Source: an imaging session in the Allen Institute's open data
# Inhibitory cells in visual cortex quieten when a running mouse stops to answer

This mouse almost never stood still. It ran through a stream of flashed pictures at about 30 cm/s, and when the picture changed it stopped dead, licked for water and ran on. The inhibitory neurons of its primary visual cortex signalled the change with a brief burst. Then, as the mouse stood at the spout, nine in ten of them fell well below their usual activity. The fall was as large as the burst and lasted several times longer. Briefer halts during the task brought a smaller fall, even with neither water nor a lick.

The same cells held a second surprise. Each picture set its own standing level of inhibitory activity, which lasted through the blank screen between flashes. In this circuit the brief visual responses ride on a background that moves further than they do, according to what the animal is doing and what it has been looking at.

## The circuit and the experiment

Cortical inhibition comes from several families of interneurons. Parvalbumin (PV) cells inhibit the bodies of excitatory neurons quickly. Somatostatin (SST) cells inhibit their dendrites. Cells containing vasoactive intestinal peptide (VIP) mainly inhibit SST cells and are inhibited by them in return. Layer 1 has further types of its own. In this four-month-old male, the calcium indicator jGCaMP8s was targeted to all inhibitory neurons, so the families were recorded together but cannot be told apart by label.

The recording covers 601 cells in eight planes, 48 to 310 µm deep, under one 400 µm square of cortex. That spans roughly layer 1 to the bottom of layer 2/3. Cells seen in two planes count once. Activity is given as ΔF/F, the percentage by which a cell is brighter than its baseline, and differences are given in points on that scale. A cell at baseline may still be firing. Each plane was imaged 9.5 times a second, so finer timings come from pooling many flashes and are uncertain by about 25 ms.

One of eight natural pictures appeared for 250 ms every 750 ms. It repeated for a block of flashes and then changed, and a lick 150 to 750 ms after the change earned water. About 4% of flashes were omitted. At this stage of the protocol the pictures are a new set, different from those used in training. Five minutes of grey screen came before and after the hour-long task, and a film ended the session.

For 40 minutes the mouse worked well. It caught 126 of 166 changes (76%) and licked at 8% of ordinary repeats. Then it quit, answering 1 of the last 109 changes while it went on running. Numbers refer to the working period unless stated otherwise.

## Stopping to answer

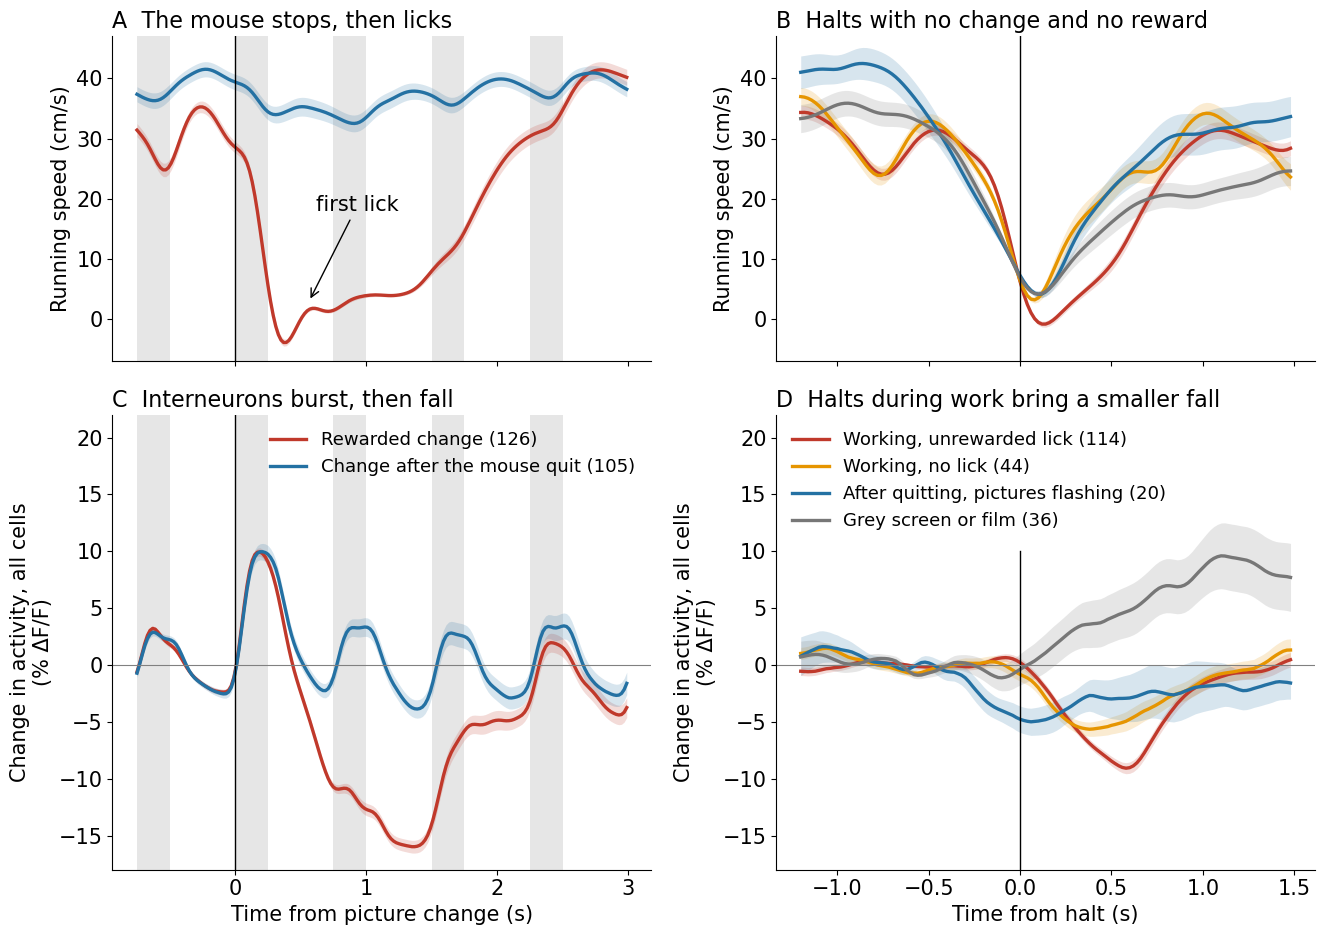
*Speed (top) and mean activity of all interneurons (bottom). Grey bars mark pictures, bands are standard errors, and brackets give numbers of events. In D the average response to each flash has been removed.*

### 1. Interneurons signal a change in about 50 ms, and the legs answer long before the tongue

A changed picture raised population activity by 11.8 points, against 4.6 for the repeat just before it. The burst was significantly larger in 323 cells and smaller in none. The two responses had already separated 40 to 60 ms after picture onset. So early a difference probably arrives with the first wave of excitation, carried by inputs that the previous picture had not adapted.

Running speed first distinguished a change from a repeat at about 170 ms. On rewarded trials the mouse was stationary by a median of 260 ms, but its first lick came only at 565 ms. It also slowed by about 9 cm/s at each ordinary flash, as though getting ready to stop. That rhythmic braking shrank to 3 cm/s once it quit.

The lick therefore understates what this animal saw. On 24 of its 40 misses it halted anyway, and 22 misses were followed by a lick that came too late.

### 2. Nearly the whole inhibitory population falls during the halt

Between 0.75 and 1.5 s after a rewarded change, mean activity had dropped from 16% to 2% ΔF/F. It dropped on 124 of 126 trials. Of the 601 cells, 534 fell significantly and five rose. The fall measured 7.5 points in the top plane and 12 to 17.5 in the other seven. The next flash, which arrived while the mouse drank, barely interrupted it. Activity began to recover as the mouse set off again and was nearly back by 2.5 s after the change.

The new picture was not sufficient to cause this. After the mouse quit, and mostly ran straight through the changes, they produced the usual burst and no fall (−0.3 points). Reward was not necessary either. When the mouse halted at an unchanged picture and licked in vain, activity fell by 6.8 points. When it halted and never licked, activity still fell by 4.7 points, going down in 42 of 44 halts. These halts were shorter than rewarded ones, and within each kind the longer halts brought the deeper falls (rank correlations 0.4 and 0.5).

The obvious explanation is locomotion, which is known to raise the activity of PV, SST and VIP cells during visual stimulation (Pakan and colleagues, eLife, 2016). If so, what matters is stopping, because above 15 cm/s activity was unrelated to speed (correlation 0.02). Stopping did not always lower activity: 36 halts during the grey screen or the film tended to raise it (+4.4 ± 2.0 points, mean and standard error). But the visual input differed there. The 20 halts made after the mouse quit, with pictures still flashing, gave a variable dip of 3.0 ± 1.6 points, not reliably different from the lick-free halts during work (p = 0.3). The session therefore cannot separate stopping to answer from simply stopping in front of these pictures.

Movement of the brain is an unlikely cause. A shift in focus should brighten a cell in one plane as it dims in the next, but in 22 of 23 cases of a cell apparently seen in two planes, both copies dimmed. Nor did the image dim uniformly, since some cells lost none of their own signal and others over a fifth. The surrounding mesh of inhibitory fibres, the neuropil, dimmed too. With its signal subtracted in full, 444 cells still fell.

The probable mechanism is a loss of excitatory drive shared by most interneurons. One guess is that a signal sustaining the cortex during running is withdrawn when the mouse stops. Another is that the mouse narrows or moves its eyes as it prepares to lick. Neither implies that excitatory cells are set free. In visual cortex, excitation and inhibition are tightly coupled (Sanzeni and colleagues, eLife, 2020), so the whole local circuit may be turning down.

### 3. The burst reports the picture, whatever the mouse does next

The first 150 ms of population activity separated changes from repeats with a score of 0.96 on held-out trials, where 0.5 is chance and 1 is perfect. The same readout scored 0.92 after the mouse had quit. The burst measured 11.7 points on hits and 11.5 on misses, though over half of those misses were merely late answers. False alarms came with no sign of an imagined change: the readout scored 0.53 at telling them from repeats the mouse ignored.

Nor did the cells foretell the action. With picture, time and speed allowed for, activity in the 400 ms before a flash predicted neither false alarms (0.51) nor hits against misses (0.57, within the range of shuffled data). The animal's running over the preceding 1.5 s predicted false alarms better, at 0.72.

On the 16 misses where the mouse did not even halt, the burst was somewhat smaller, at 9.5 points. That difference was not reliable (p = 0.1), and nearly all of those misses were changes to the same three pictures. The burst probably reflects visual input, and it showed no clear trace of the choice that followed.

## Cells that take turns

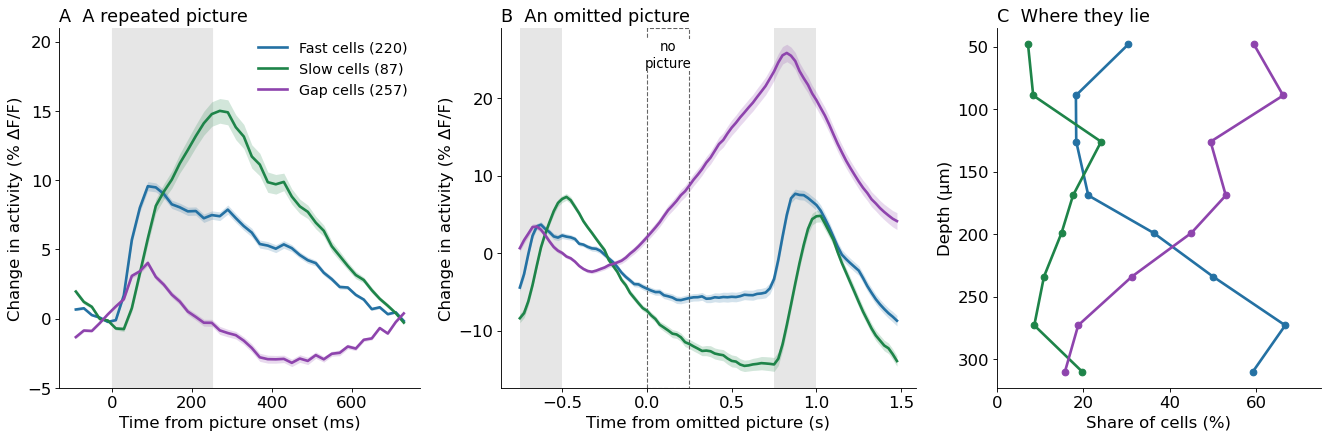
*A: responses to repeats, with standard errors across cells. B: responses around 87 omissions during which the mouse kept running and did not lick. C: each group's share of the cells at each depth.*

### 4. Activity passes from fast cells to slow cells to gap cells

Within each 750 ms cycle the cells became active in a consistent order. A group of 220 fast cells reached half their peak response in a median of 50 ms and peaked near 110 ms. Another 87 slow cells needed about 100 ms to reach half their peak and went on climbing until 270 ms, just after the picture vanished. The division, drawn at 80 ms, cuts through a continuum, but cells largely kept their places in the order across separate halves of the data (rank correlation 0.87).

A third group of 257 gap cells, defined by rising during omissions, ran in the opposite phase. They gave a small blip at picture onset, sank as the slow cells rose, reached their low point at 450 ms, and climbed again through the blank.

Depth sorted these roles. Gap cells made up 58% of cells in the top three planes (48 to 126 µm) and 17% in the bottom two (273 and 310 µm). Fast cells went the other way, from 22% to 63%.

The pattern suggests PV cells for the fast group and SST cells for the slow one, since SST cells are known to respond late to small visual stimuli (El-Boustani and Sur, Nature Communications, 2014). Gap cells probably include VIP cells and layer 1 types. These identities are guesses. The fast group is the least secure, because the neuropil also responds quickly. Subtracting it in full cut the number of flash-driven cells, across all groups, from 456 to 299, and halved the fast group. The lag between fast and slow cells survived, as did the sorting by depth.

### 5. Gap cells climb whenever the screen stays blank

When a flash was omitted, gap cells kept climbing until the next picture arrived, gaining 19 points on average. Slow cells lost 11 points over the same interval. The climb was unrelated to changes in running speed, and 246 cells still showed it after full neuropil subtraction.

It is tempting to read this as surprise at the missing picture. But the rise began before the picture was due and passed that moment without a jump, as spiking in visual cortex does in this task (Nitzan and Buzsáki, Science Advances, 2025). The same cells also preferred a blank screen when nothing was missing. The more a cell ramped during omissions, the more it favoured the opening grey screen over the task (rank correlation 0.71). When the task ended, 96% of gap cells became more active, and when the film began, 93% became less active.

Release from suppression is the simplest account. VIP cells are suppressed by high contrast, and their contrast preference is complementary to that of SST cells (Millman and colleagues, eLife, 2020). Slow cells may hold gap cells down during each picture and let go as their own activity fades.

The mouse almost never licked during an omission (2 of the 83 that did not closely follow a lick), but it licked at 48% of the pictures that came next. The size of the ramp did not predict which.

## What a picture leaves behind

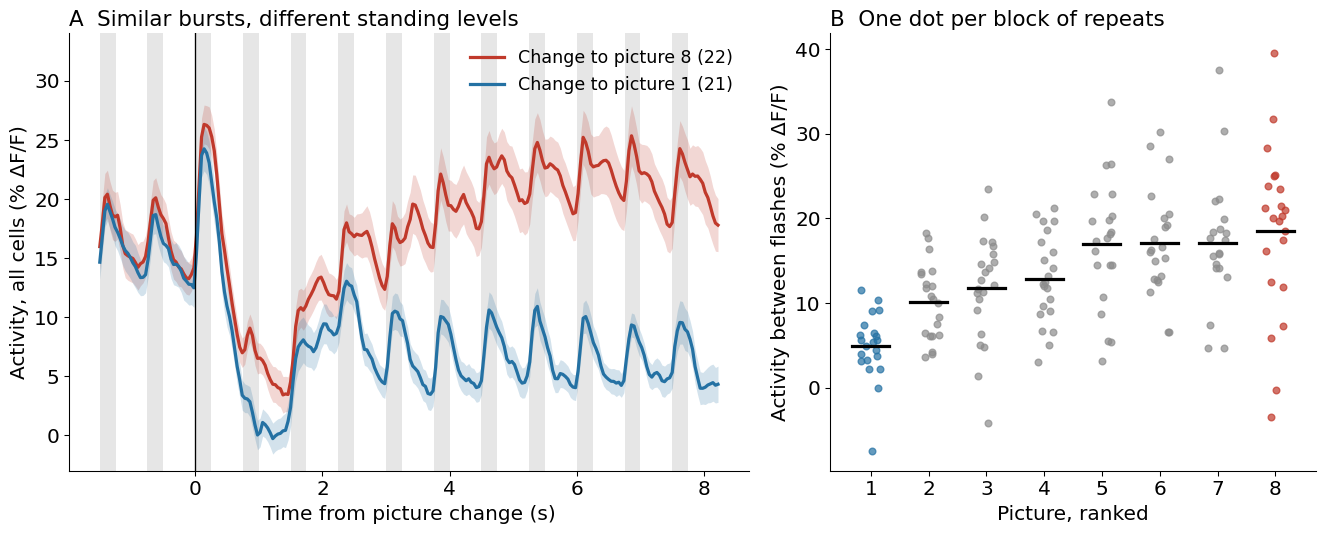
*A: mean activity after changes to the two extreme pictures. B: activity in the last 200 ms of the blank, from the fifth flash of each block onward. Black lines are means.*

### 6. Each picture sets its own standing level of inhibitory activity

Between flashes the screen was always the same grey, yet the interneurons' activity there depended on which picture was being repeated. It averaged 4.9% ΔF/F for the lowest picture and 18.5% for the highest. That spread is nearly three times the response to an ordinary flash. With time and speed allowed for, picture identity explained 39% of the variation among 170 blocks, against 4% for shuffled labels.

The population largely moved together. During the lowest picture, 335 cells were significantly less active than during the others, and only 16 were more active. The mouse ran equally fast for the two extremes (35 and 34 cm/s). The pictures' levels were similar after it quit (correlation 0.82), so the effect does not depend on working for water.

Leftover calcium from larger onset responses does not explain it, because the two extreme pictures evoked almost identical jumps at each repeat (4.4 and 4.2 points). The highest picture did draw a second rise just after it vanished, in 81 cells against 14 for the lowest, and this may supply part of its level. But the two still differed by about 12 points at the end of an omission, more than a second after the picture was last seen. The difference also built slowly, from about 3 points over the first three flashes to between 13 and 15 from the fifth on. The levels took several flashes to separate even after the mouse had quit and ran through the changes.

Cells also carried a finer pattern. Their activity in the blank identified the picture in over 99% of held-out cases, where chance is 12.5%. At the end of an omission it still did so in 87%. Slow calcium decay may contribute to this readout.

Each picture may leave the pathway in its own state of adaptation, which changes the steady drive onto interneurons. A picture-dependent change in pupil size or gaze could also build over seconds. Whatever its source, the level bore no orderly relation to how well the mouse caught the next change.

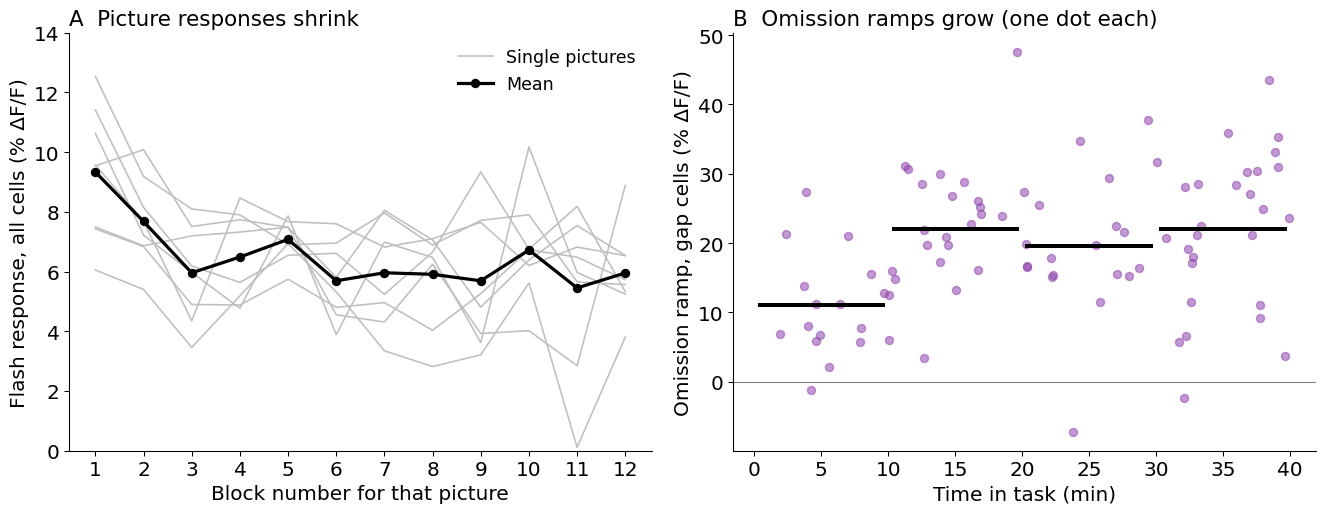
*A: mean response to the first eight flashes of each block, including the change itself. B: the gap cells' climb during single omissions, with ten-minute means in black.*

### 7. Responses to the new pictures shrink within minutes

In a picture's first block, its flashes raised population activity by 9.3 points. The response was 7.7 in the second block and averaged 6.1 over the next ten. All eight pictures declined. A picture's very first flash stood out most, at about 18 points against 11 for later changes to it. The third block typically came just six minutes into the task. Pictures made their debuts at different times, and a first block still stood out, by about 2 points, after allowing for elapsed time and speed. The excitation evoked by each picture probably weakens over its first few dozen flashes.

The gap cells' omission ramp changed in the opposite direction, and later. It averaged 11 points in the first ten minutes and 21 over the next thirty. That split was chosen by eye, but the difference held with picture and speed taken into account.

Earlier work found that VIP cells are driven by novel pictures, whereas with familiar ones they are suppressed and ramp during omissions (Garrett and colleagues, eLife, 2020). That comparison was between whole sessions. Here many interneurons were already ramping within minutes of meeting a nominally new set. The ramp's growth could reflect familiarity, but no familiar pictures were shown for comparison, and omission ramps also grew over the session in Nitzan and Buzsáki's data. The first blocks also brought five free rewards and running at half the later speed, so settling arousal could produce part of both trends.

## How far this reaches

This is one session in one mouse, with no excitatory cells and no record of the eyes or pupil. Calcium in interneurons indicates their activity, not the inhibition their targets receive.

One striking feature should not be read as biology. After the mouse quit, the population appeared to grow steadily more active. But cells on one side of the field brightened by about 40% while those on the other dimmed by 6%, and the neuropil showed the same gradient. That points to a change in the light path. The late comparisons above therefore rest on changes over seconds or across screen transitions. In the 223 cells whose surroundings kept their brightness, a change still evoked 2.4 times the response to a repeat after the mouse quit, against 2.5 to 2.7 before.

The main open question is what the excitatory cells do while the mouse stands at the spout. If they fall with the interneurons, this part of visual cortex turns down as a whole for about a second after each answer.

